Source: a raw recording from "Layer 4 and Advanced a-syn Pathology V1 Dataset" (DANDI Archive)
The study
Alpha-synuclein preformed fibrils, which seed Lewy-like aggregates, were injected into mouse primary visual cortex (V1). Neuronal calcium was then imaged in vivo, in layer 4 at 3-6 months after injection and in another mouse line at an advanced stage of pathology.

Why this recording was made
It is one of many runs in the collection, not chosen for its content. It is a spontaneous activity run in live Scnn1a-Cre:GCaMP8s mouse 1161, 3 months after injection; the file does not say whether this mouse got fibrils or was a control. GCaMP8s, mainly in layer 4 excitatory neurons, brightens when they fire; it does not label aggregates. Left: two-photon fluorescence. Right: rise above baseline (dF/F against each pixel's 30th percentile in this clip), black 0% to white +116%, with extra smoothing and dim pixels damped; fine speckle is noise and embossed edges are tissue motion. The clip is 600 of 3000 raw frames taken at 10 Hz, four averaged per frame (0.4 s), 0 to 59.6 s. Frames were rigidly aligned (largest shift 4 px); bleaching was not corrected. Contrast is fixed within this movie only. Scale is not recorded; orientation may be rotated or mirrored.

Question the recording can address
Which cells or regions change in calcium signal during this minute, when, and how are the changes arranged in space and time?

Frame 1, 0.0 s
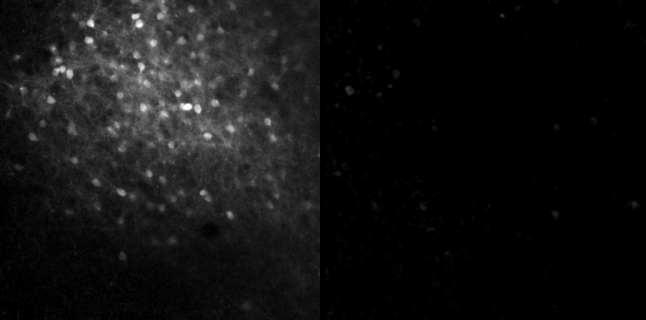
These are mainly layer 4 excitatory neurons of mouse primary visual cortex, the main cortical target of visual input relayed by the thalamus. They also excite one another locally and pass signals on to layer 2/3. When a neuron fires, calcium enters through voltage-gated channels and binds GCaMP8s, so its cell body brightens within a fraction of a second and then fades as calcium is cleared. Scattered round somata sit in a diffuse mesh of labelled dendrites and axons, while the dark round gap below the main cluster is probably a blood vessel. The run asks how this network behaves spontaneously; in fibril-injected animals, seeded synuclein aggregates might disturb that activity, but this mouse's treatment is unknown and GCaMP cannot show aggregates.

At the start the population is mostly quiet. Only a few separated somata stand faintly above their own baseline, and the neuropil shows no shared rise, so no network-wide event is under way. Several of the brightest cells, including the adjacent pair in the densest region, show almost no rise: their brightness probably reflects high indicator expression or steady resting calcium rather than a current burst. The faint cells could be firing weakly or recovering from earlier activity; one frame cannot tell.

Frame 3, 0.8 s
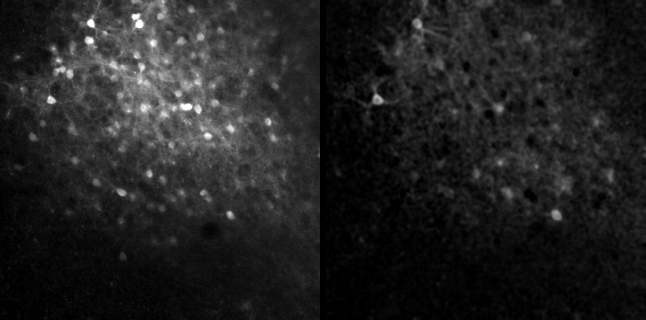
The local network has moved from quiet into a shared rise in activity. Within 0.4 s the neuropil mesh lifts above baseline across the labelled region and stays raised at 0.8 s, about 15% up, probably reflecting summed calcium in many labelled dendrites and axons.

Individual neurons join at different times. The soma beside the presumed vessel is already raised at 0.4 s and stays so, while an elongated neuron nearby rises and then fades. By 0.8 s two somata at the opposite edge of the cluster brighten strongly, along with their proximal dendrites. That pattern suggests bursts, with calcium entering both compartments. Many other somata remain dark holes in the raised neuropil. The tissue is steady here and almost no soma falls clearly below its own baseline, so the dark cells are probably ones that did not join, and the recruitment is selective.

Recurrent excitation, thalamic input or an arousal change could all drive this, and the movie cannot yet separate them.

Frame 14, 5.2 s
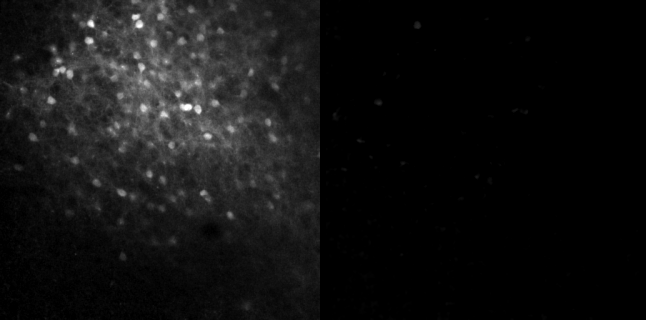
The shared activity rise peaks and then ends, returning the population almost to baseline within about three seconds. The neurons do not peak together: the soma that led at the cluster's edge is fading by 1.6 s, just as its neighbour reaches its maximum with calcium along its dendrites. A small bright spot with a short process, perhaps part of an out-of-plane neuron, also peaks then. Another soma climbs from about 1.2 s to a peak at 2.4 s and is still raised at 3.2 s, as the neuropil falls. By 5.2 s only a few somata keep a faint residue. The fall probably reflects firing stopping and calcium being cleared; adaptation, inhibition or fading input could stop it.

The neuropil is highest at 2.4 s, when tissue motion also blurs the cells. Sideways blur spreads light without adding any, yet fluorescence summed over the whole labelled region is highest then too, so much of this peak is probably calcium. The animal may have moved, so arousal is a plausible driver. The dark somata at 2.4 to 2.8 s are partly a product of that blur, but few drop below their own baseline, and the ones seen before the motion still point to selective recruitment.

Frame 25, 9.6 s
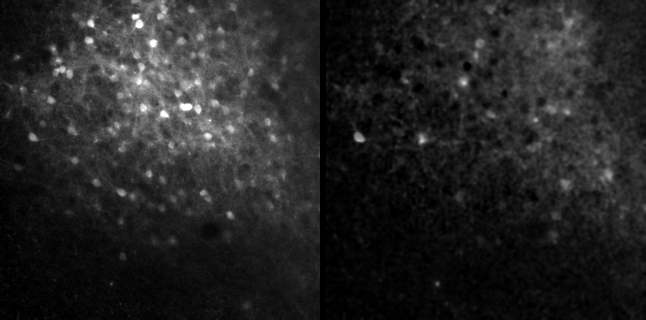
The network enters a second, less uniform period of activity. After near silence, small patches of neuropil and a few somata rise at 6.8 s; the mesh lifts more widely at 7.2 s, sinks by 8.0 s, then rises more strongly by 9.6 s, highest on the side away from the outlying left-edge neurons. Stop-start waves like this would fit fluctuating thalamic or recurrent drive, or brief arousal, but no behaviour is recorded here.

One left-edge soma brightens at 6.8 s, eases at 8.0 s and reaches its strongest level at 9.6 s, probably through renewed firing while calcium from earlier bursts remains. Another soma toward the cluster's centre joins at 9.2 s and is brighter at 9.6 s, with a faint process beside it.

Dark soma-shaped holes return with the neuropil rise, although the tissue barely moves, so they are best read as cells left out of the event. The bright spot in the dense region, up since 7.2 s, sits just below one of them and stays raised through the 8.0 s dip; it is probably an active cell or process of its own rather than a product of shifting depth.

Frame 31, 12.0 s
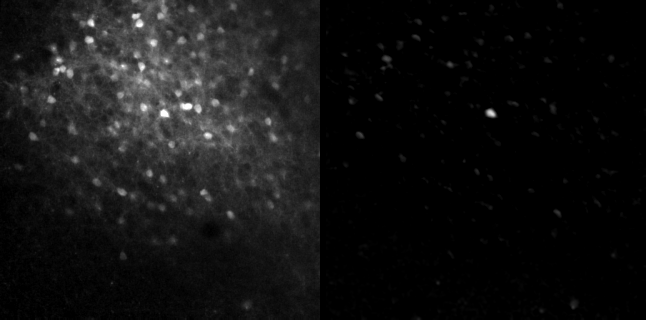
One neuron just beside the bright adjacent pair takes over as the strongest responder, while the two cells that led at 9.6 s drop out. It is already partly raised at 10.0 s, climbs sharply by 10.4 s, stays near the top of the display from 10.8 to 11.6 s and is still bright but falling at 12.0 s. A plateau this long probably needs repeated spikes, with calcium entering faster than it is cleared. A faint strand below it could be its dendrite. The left-edge soma and the more central one have dimmed by 10.8 s, so activity is passing between cells rather than locking them together.

The neuropil rise spreads across the labelled region, peaks at 11.2 s at about 35% above baseline, halves by 11.6 s and is gone at 12.0 s. The whole field falls together, sparsely labelled tissue included, but that tissue also rises and falls with the neuropil, probably as scattered light, so the drop fits shared drive switching off. Somata in the upper-left cluster brighten at 11.2 s with embossed edges that show tissue motion; several are still raised at 11.6 s, when the cells are sharp again, so some of that rise is probably firing.

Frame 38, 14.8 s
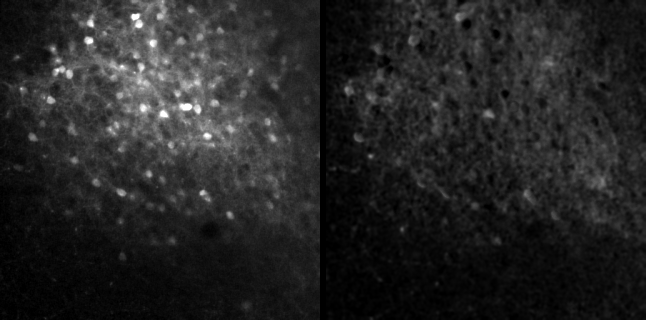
The network falls almost silent between 12.0 and 13.6 s, then enters a third shared rise. The neuron beside the bright adjacent pair fades gradually over about 1.6 s, while the neuropil is already at baseline. Its firing probably tapers off as a large calcium load is cleared. One soma above the presumed vessel brightens alone at 12.8 s and is mostly gone by 13.6 s, so a cell can be active without a visible population event.

Scattered somata rise faintly at 14.0 s, including the vessel-side cell that was early in the first event. The neuropil then lifts broadly at 14.4 s and more strongly by 14.8 s, with patches highest on the side away from the left-edge neurons. That order could reflect a few cells leading shared drive, but one repeat is weak evidence. Thin bright rims beside some somata at 14.8 s show only a slight tissue shift. The cells stay sharp and none drops clearly below its own baseline, so most of the rise, about 20% by then, is probably calcium.

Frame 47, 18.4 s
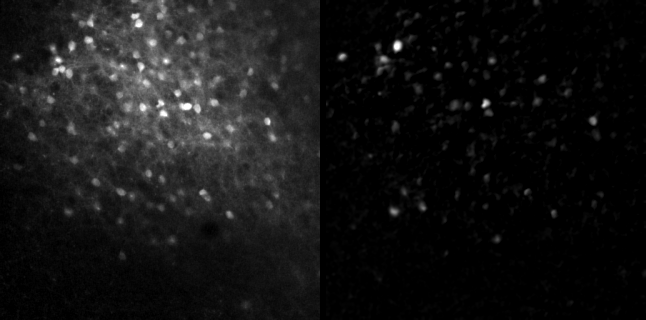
The third shared rise recruits the strongest set of individual neurons so far, then collapses. The neuropil climbs broadly at 15.2 s before most strong somata appear, fitting shared synaptic drive followed by spiking in selected cells, though some motion blur accompanies that early lift.

A spot with flanking processes flares at 15.6 s and fades into the mesh by 16.8 s. By 16.0 s a neuron to its side, just above a soma in the dense region, is bright, with a thin process above it that is probably its dendrite, and a soma at the cluster's lower-left edge joins. An upper-left soma is intense by 16.4 s, while one near the right edge builds to a peak around 17.2 to 17.6 s. Repeated spikes probably sustain these responses.

Tissue motion is strongest at 17.2 to 17.6 s and sharpens the dark somata, yet nearly all of them stay at or above their own baseline. The neuropil then drops from about 31% above baseline to zero within 0.8 s, mostly as calcium is cleared. The leading somata outlast it as compact, fading signals, making their calcium rises credible.

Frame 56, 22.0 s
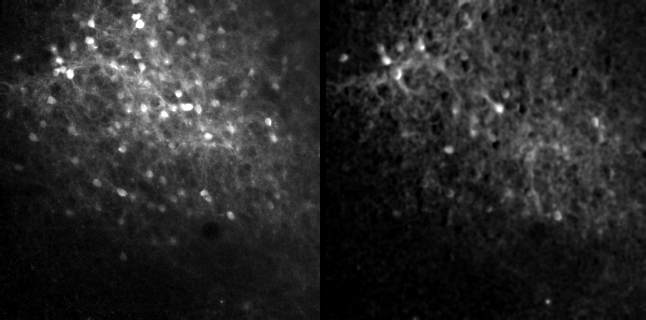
The network stays near silence until 19.6 s, makes a brief, weak rise at 20.0 s that sinks by 20.8 s, then builds a stronger fourth event. The intense upper-left soma dims sharply by 19.6 s but keeps a faint signal to 22.0 s. GCaMP8s decays faster than that after isolated spikes, so this cell probably keeps firing at a low rate or clears a large calcium load slowly.

One soma below the dense region is bright by 21.6 s, while the neuropil is still modest. By 22.0 s the mesh rises broadly, and a neuron beside the bright adjacent pair lights up with a short oblique process, probably its dendrite. It is a close neighbour of the cell that led near 10.8 s, not the same one, so this small group takes turns. Upper-left somata also brighten, with long curved processes. These are probably dendrites filling with calcium during a burst: the cells are as sharp as in quiet periods, although a small shift could still help bring a thin process into view.

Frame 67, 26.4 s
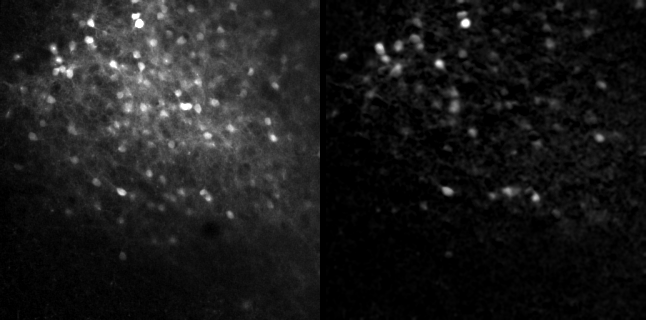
The fourth event becomes the longest so far, about four seconds, and recruits more neurons than the earlier ones before the neuropil falls to near baseline by 26.4 s. The mesh dips around 24.0 s and rises again by 25.6 s, so the drive probably comes in pulses.

Activity again passes between cells. The neuron beside the bright adjacent pair and the vessel-side cell are strong at 22.8 s, but both drop by 23.6 s. A soma at the top edge, with a dendrite-like process, and another inward from the upper-left cluster then stay bright to 26.4 s, probably by repeated spiking. Lower-edge neurons strengthen until 25.6 s, while the soma below the dense region flares at 22.0 s and again at 24.8 s, consistent with separate bursts.

The tissue stays sharp and in place through the end of the event, so the collapse, from about 34% above baseline at 25.6 s to 7% at 26.4 s, is probably a true loss of shared activity. The dark cells simply lose their contrast as the mesh around them dims. Compact signals in the upper-left somata survive it, consistent with calcium still high in cells that fired hardest.

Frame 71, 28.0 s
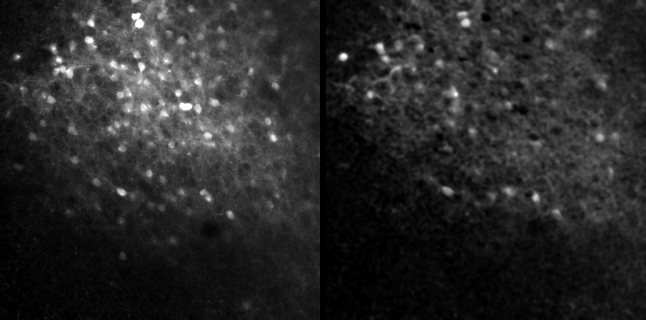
The network stays near baseline for less than a second, then starts a fifth shared rise, so the collapse at 26.4 s was a short pause within a longer active period. The outlying left-edge soma moves first: it has dimmed by 26.4 s, reaches the top of the display by 26.8 s while the neuropil is still low, and stays there to 28.0 s, probably through a burst of repeated spikes. The mesh then lifts at 27.2 s, holds, and strengthens by 28.0 s.

Several neurons left over from the fourth event decline. The top-edge soma fades only slightly, the one inward from the upper-left cluster loses more, and an upper-left pair that is strong around 26.8 to 27.2 s is falling by 28.0 s. The vessel-side cell joins only at 28.0 s, after the neuropil, which weakens the idea that it leads these events.

The tissue is as sharp and steady as during the pause. The dark cells that stand out again as the mesh rises are therefore probably neurons left out of the event, and the curved processes near the upper-left cluster at 28.0 s are probably dendrites carrying calcium.

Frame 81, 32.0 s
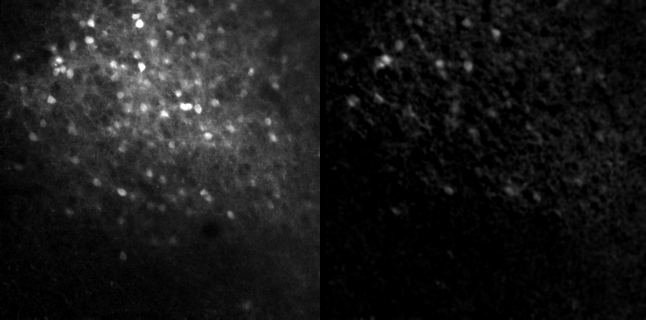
The fifth event lasts about four seconds before the network drops to near silence at 32.0 s. Its neuropil is highest at 30.0 s, sinks by 30.8 s and partly rebounds at 31.2 s, again suggesting pulsed drive, although tissue motion blurs the cells from 30.0 s on.

Activity still passes between cells. A soma below the dense region peaks at 28.8 to 29.2 s, probably in a brief burst, then fades. The left-edge soma stays intense to 30.0 s, remains high to 31.6 s, then falls by half at 32.0 s. One soma inward from the upper-left cluster flares at 30.0 to 30.8 s, a top-edge neuron is strongest at 30.4 to 30.8 s, and an upper-left soma with short processes is intense from 30.4 s and outlasts the mesh.

The elongated lower-edge neuron nearly vanishes at 31.2 s but is faintly visible at 32.0 s, so the motion probably caused part of that drop. Beside the bright soma above the vessel lies a dark neighbour that is near its own baseline at 28.0 s, before the motion; these look like two separate neurons, only one of them active, so the bright one's rise is credible.

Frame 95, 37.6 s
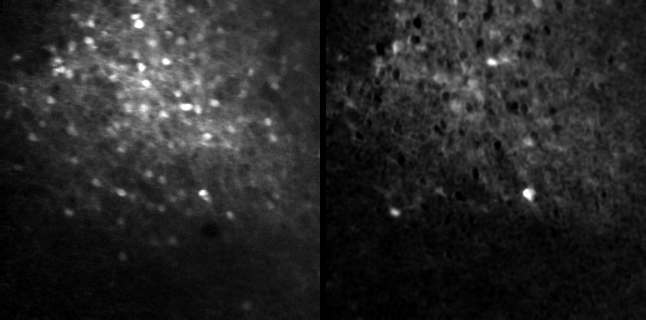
The network falls quiet, makes one brief, weak rise, returns to a deep silence at 35.6 s, close to the one at 13.6 s, then enters another strong shared event. The leftover somata are faint by 32.8 s. By 34.0 s the neuropil lifts slightly while a lower-edge neuron with a dendrite-like process, a top-edge soma with a fine process and a left-edge soma brighten. The tissue is steady during this rise, so real firing in a small set of cells is its likeliest source. Those somata keep a faint signal at 34.8 s after the mesh has gone, as calcium is cleared.

The mesh rises weakly at 36.4 to 36.8 s before most somata respond, again fitting shared drive ahead of selective spiking. By 37.6 s a soma above the presumed vessel becomes intense, along with one at the lower-left edge and one in the upper dense region with a short process beside it, probably in bursts. The cells are blurred by movement at 37.6 s, which makes small signals uncertain. Few somata fall below their own baseline, however, and the summed fluorescence rises by about a quarter, so the event itself is probably calcium.

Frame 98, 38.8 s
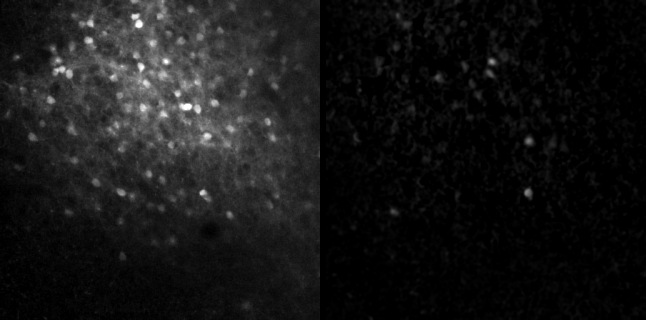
The shared event ends after about two seconds, roughly half as long as the two before it, so drive to the network is brief this time. The neuropil stays high to 38.0 s, drops steeply by 38.4 s and reaches baseline at 38.8 s. Most of that fall comes while the cells are still blurred; they sharpen only at 38.8 s, so returning focus does not explain it, and firing has probably stopped.

The recruited somata fade more slowly. The lower-left one declines first; the soma above the vessel and the upper dense-region one stay intense to 38.0 s, then weaken as calcium is cleared after their bursts. They last through both the blurred and the sharp frames, which makes their firing credible. The process beside the upper soma fades sooner, as a thin dendrite would if it clears calcium faster, though motion could also remove it.

The soma below the dense region strengthens at 38.0 s and persists. A small soma just beneath the upper one appears only at 38.8 s, through late firing or a return to focus.

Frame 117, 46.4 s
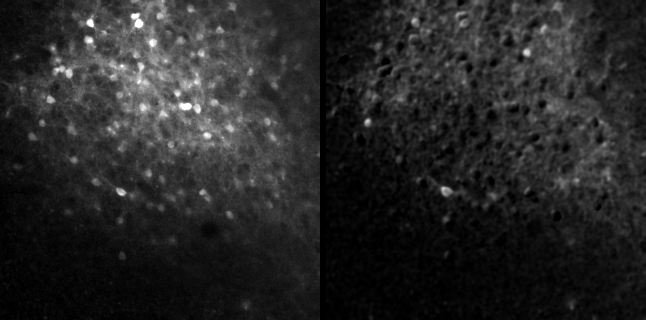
The network goes through its longest lull so far, about six seconds without a strong shared rise, then enters a new event. Leftover calcium clears first: the soma below the dense region is faint at 40.0 s and gone by 41.2 s, while the one above the vessel lingers slightly longer. Two distant neurons brighten during the lull, at 40.4 to 41.2 s: the elongated lower-edge neuron, with its dendrite-like process, and an upper-left soma. Both fade by 41.6 s, again showing firing outside a large population event.

At 42.4 s the tissue clearly moves, blurring cells and embossing their edges, yet the neuropil only reaches baseline. Motion therefore need not produce a large apparent rise, which supports a real calcium increase in the bigger events, although depth shifts may differ.

The mesh lifts weakly at 45.2 s and strongly by 46.4 s, when the elongated lower-edge neuron and its process, a left-edge soma and one in the upper part of the field are bright, probably bursting. Dark cells stand out in the mesh, but at 46.4 s the image is sharp and they are not below their own baseline, so they are probably neurons left out.

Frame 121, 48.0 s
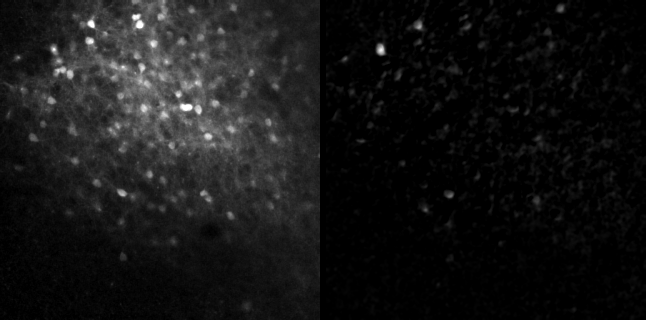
The shared event holds for less than a second more, weakens by 47.6 s and ends by 48.0 s, so this is another short bout. Its neuropil stays high through 47.2 s, then falls by about a quarter of baseline fluorescence in 0.8 s. The cells are equally sharp before and after, so the drop is probably a real fall in calcium.

Activity moves between neurons as it ends. The elongated lower-edge neuron and its dendrite-like process peak at 46.8 s, then fade gradually, as expected after a burst. The left-edge and upper-field somata drop sharply by 46.8 s, probably through fast clearance after brief firing. A soma beside the bright pair brightens at 47.2 s and is nearly gone by 48.0 s, a short response next to two cells that stay near baseline.

An upper-left soma, briefly bright at 45.6 s, lights up again at 47.2 s, becomes intense by 47.6 s and outlasts the mesh, probably through repeated spikes. Its firing therefore strengthens while population activity is waning.

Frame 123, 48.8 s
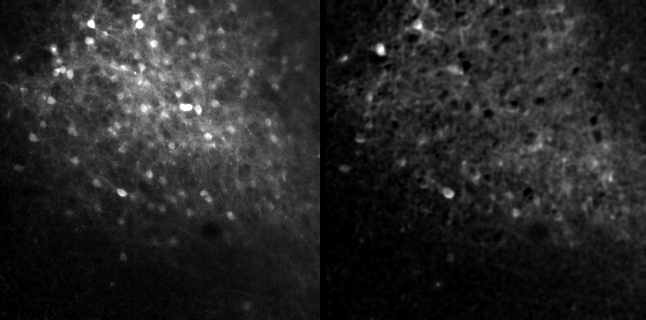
The network restarts after less than a second near baseline, so the bout I called ended at 48.0 s may be one pulse of a longer active period, as happened around 26.4 s. The neuropil lifts faintly at 48.4 s, then broadly by 48.8 s, most on the side away from the left-edge neurons, probably as shared synaptic drive returns.

Neurons from the previous bout are active again or still. The elongated lower-edge neuron, which had been fading, strengthens through 48.8 s, probably by firing anew on top of leftover calcium. The upper-left soma stays intense across the pause, so it probably keeps spiking while population drive is low. A soma nearer the top edge brightens again with short radiating processes, as expected if calcium enters its dendrites.

The tissue holds its position and sharpness from 48.0 to 48.8 s, so the neuropil jump of about 20% is probably calcium, and the dark cells within it are ones that did not join. The elongated patch beside one of them could be an active cell or process slightly out of focus.

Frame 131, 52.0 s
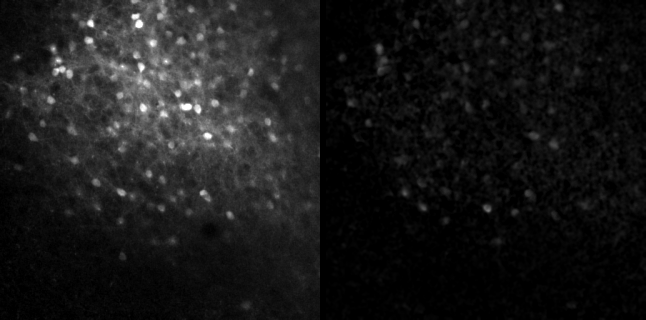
The renewed activity lasts about three seconds before the network falls almost silent at 52.0 s. With the previous bout, this makes a period of roughly six seconds broken by a brief pause, which fits repeated pulses of shared drive. The neuropil stays broadly raised through 50.8 s, dips at 51.2 s, partly rebounds at 51.6 s and then collapses.

The neurons still burst at different times. The elongated lower-edge neuron and the intense upper-left soma drop by 50.0 s, so their firing probably wanes while population activity continues. A soma just above the presumed vessel flares at 49.2 s and is faint by 50.0 s, when another at the top edge brightens.

Embossed edges at 50.8 s show strong tissue motion, and the cells stay somewhat blurred from 50.4 to 51.6 s. They are sharp again at 52.0 s, so small changes across this stretch are uncertain, including the upper-left soma's late signal, though the summed fluorescence does fall. Two neighbouring somata below the bright pair keep a weak signal at 52.0 s, consistent with calcium still being cleared.

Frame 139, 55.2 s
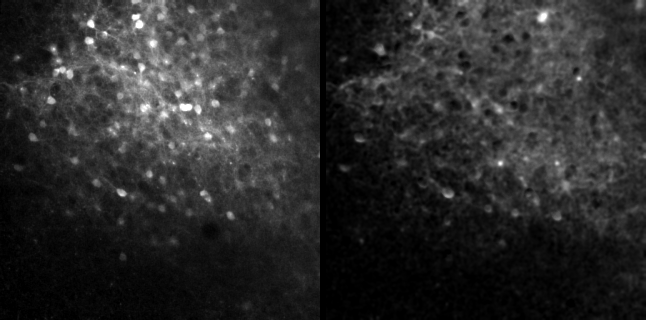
The network passes through its most complete silence so far, then re-enters a shared event almost in one step. Calcium left from the last bout is cleared by 53.2 s, and neither somata nor neuropil rise much through 54.8 s, apart from thin edges that fit slight tissue motion. Firing is probably sparse and shared drive weak in this pause.

By 55.2 s the mesh is raised about 30% across the labelled region, within 0.4 s and with no clear early cell beforehand. That further weakens the idea that particular neurons lead these events and better fits sudden shared input, perhaps with arousal. A top-edge soma becomes intense, so it is probably bursting.

This jump comes without visible movement: the tissue keeps the position and sharpness it had during the silence, and over a third of the measured somata rise by more than 30%. It is therefore strong evidence for a real population event. The small bright spots and curved processes that appear are probably dendrites or parts of out-of-plane neurons filling with calcium; one spot flared in the same place at 1.6 s.

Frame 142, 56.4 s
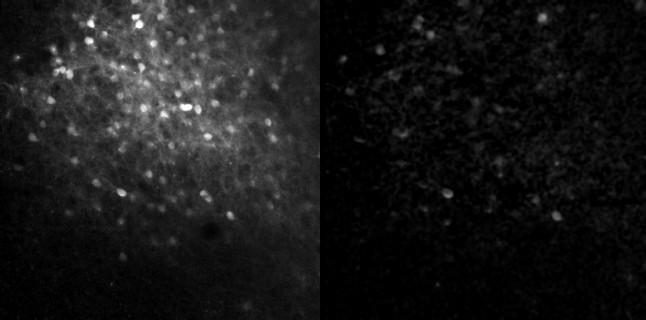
The shared event ends about as abruptly as it began, making it one of the shortest strong bouts so far. The neuropil strengthens slightly to 55.6 s, weakens by 56.0 s and is almost at baseline by 56.4 s, so shared drive probably lasts only about a second. The tissue keeps its position and sharpness throughout, so the fall from about 31% to 4% above baseline in 0.8 s is probably calcium being cleared after firing stops together across the network.

Two lower-edge cells outlast the mesh: the elongated neuron and the vessel-side cell are compact, filled somata at 56.4 s, with calcium still being cleared after real firing. The top-edge soma dims gradually after its burst, and a few upper-left somata keep a faint signal. The small bright spots fade by 56.4 s, as thin dendrites would if they clear calcium quickly.

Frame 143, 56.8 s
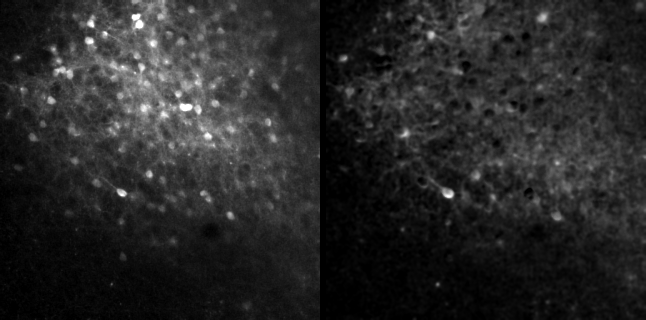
The network restarts within 0.4 s of falling almost to baseline, so the bout I called one of the shortest was probably one pulse of a longer active period, as at 26.4 and 48.0 s. The neuropil lifts by about 20% across most of the labelled region at once, again favouring returning shared drive, from thalamic, recurrent or arousal-related input, over spread from one cell.

The elongated lower-edge neuron, which stayed raised through the pause, brightens further as its thin process becomes visible. It is probably firing again before its earlier calcium is cleared, with spikes travelling back into the dendrite. A soma near it and another toward the left side of the cluster also rise, while the top-edge soma recovers a little.

The image is as sharp as during the pause and no soma falls clearly below its own baseline, so this restart is probably neural rather than a change of focus. The many dark cells, including the one above the vessel and one next to that process, are best read as neurons that sit this pulse out.

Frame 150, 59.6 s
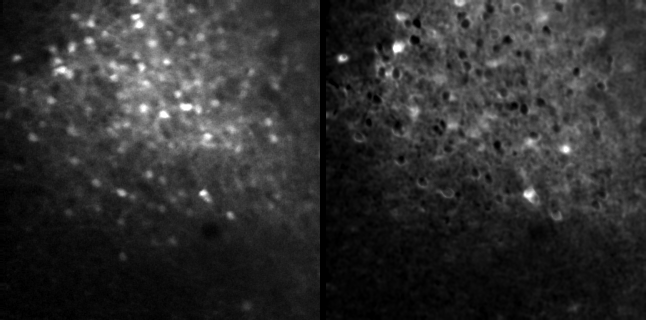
The network lets one pulse fade and then enters another shared rise, which is still under way when the clip ends, so its length is unknown. The neuropil weakens by 57.6 s, while the elongated lower-edge neuron stays bright to 58.4 s and then fades, probably as its firing stops and calcium is cleared. Its hollow outline at 59.6 s also points to displacement.

The outlying left-edge soma is intense by 58.0 s, before the mesh fully recovers, much as at 26.8 s. It may respond early to shared drive, but two cases cannot show that it triggers the event. The mesh strengthens from 58.8 s as an upper-left soma and several dense-region cells join. The soma just above the presumed vessel becomes intense at 59.2 s and stays so as the left-edge cell dims, so activity again passes between neurons.

The neuropil is at its highest of the clip at 59.2 s, about 37% up, when nearly half the measured somata rise by more than 30%, so the event is probably real. Blur at 58.8 and 59.6 s shows tissue motion around it, leaving the timing of faint cells uncertain. Compact somata that persist across frames remain the better evidence for bursting.

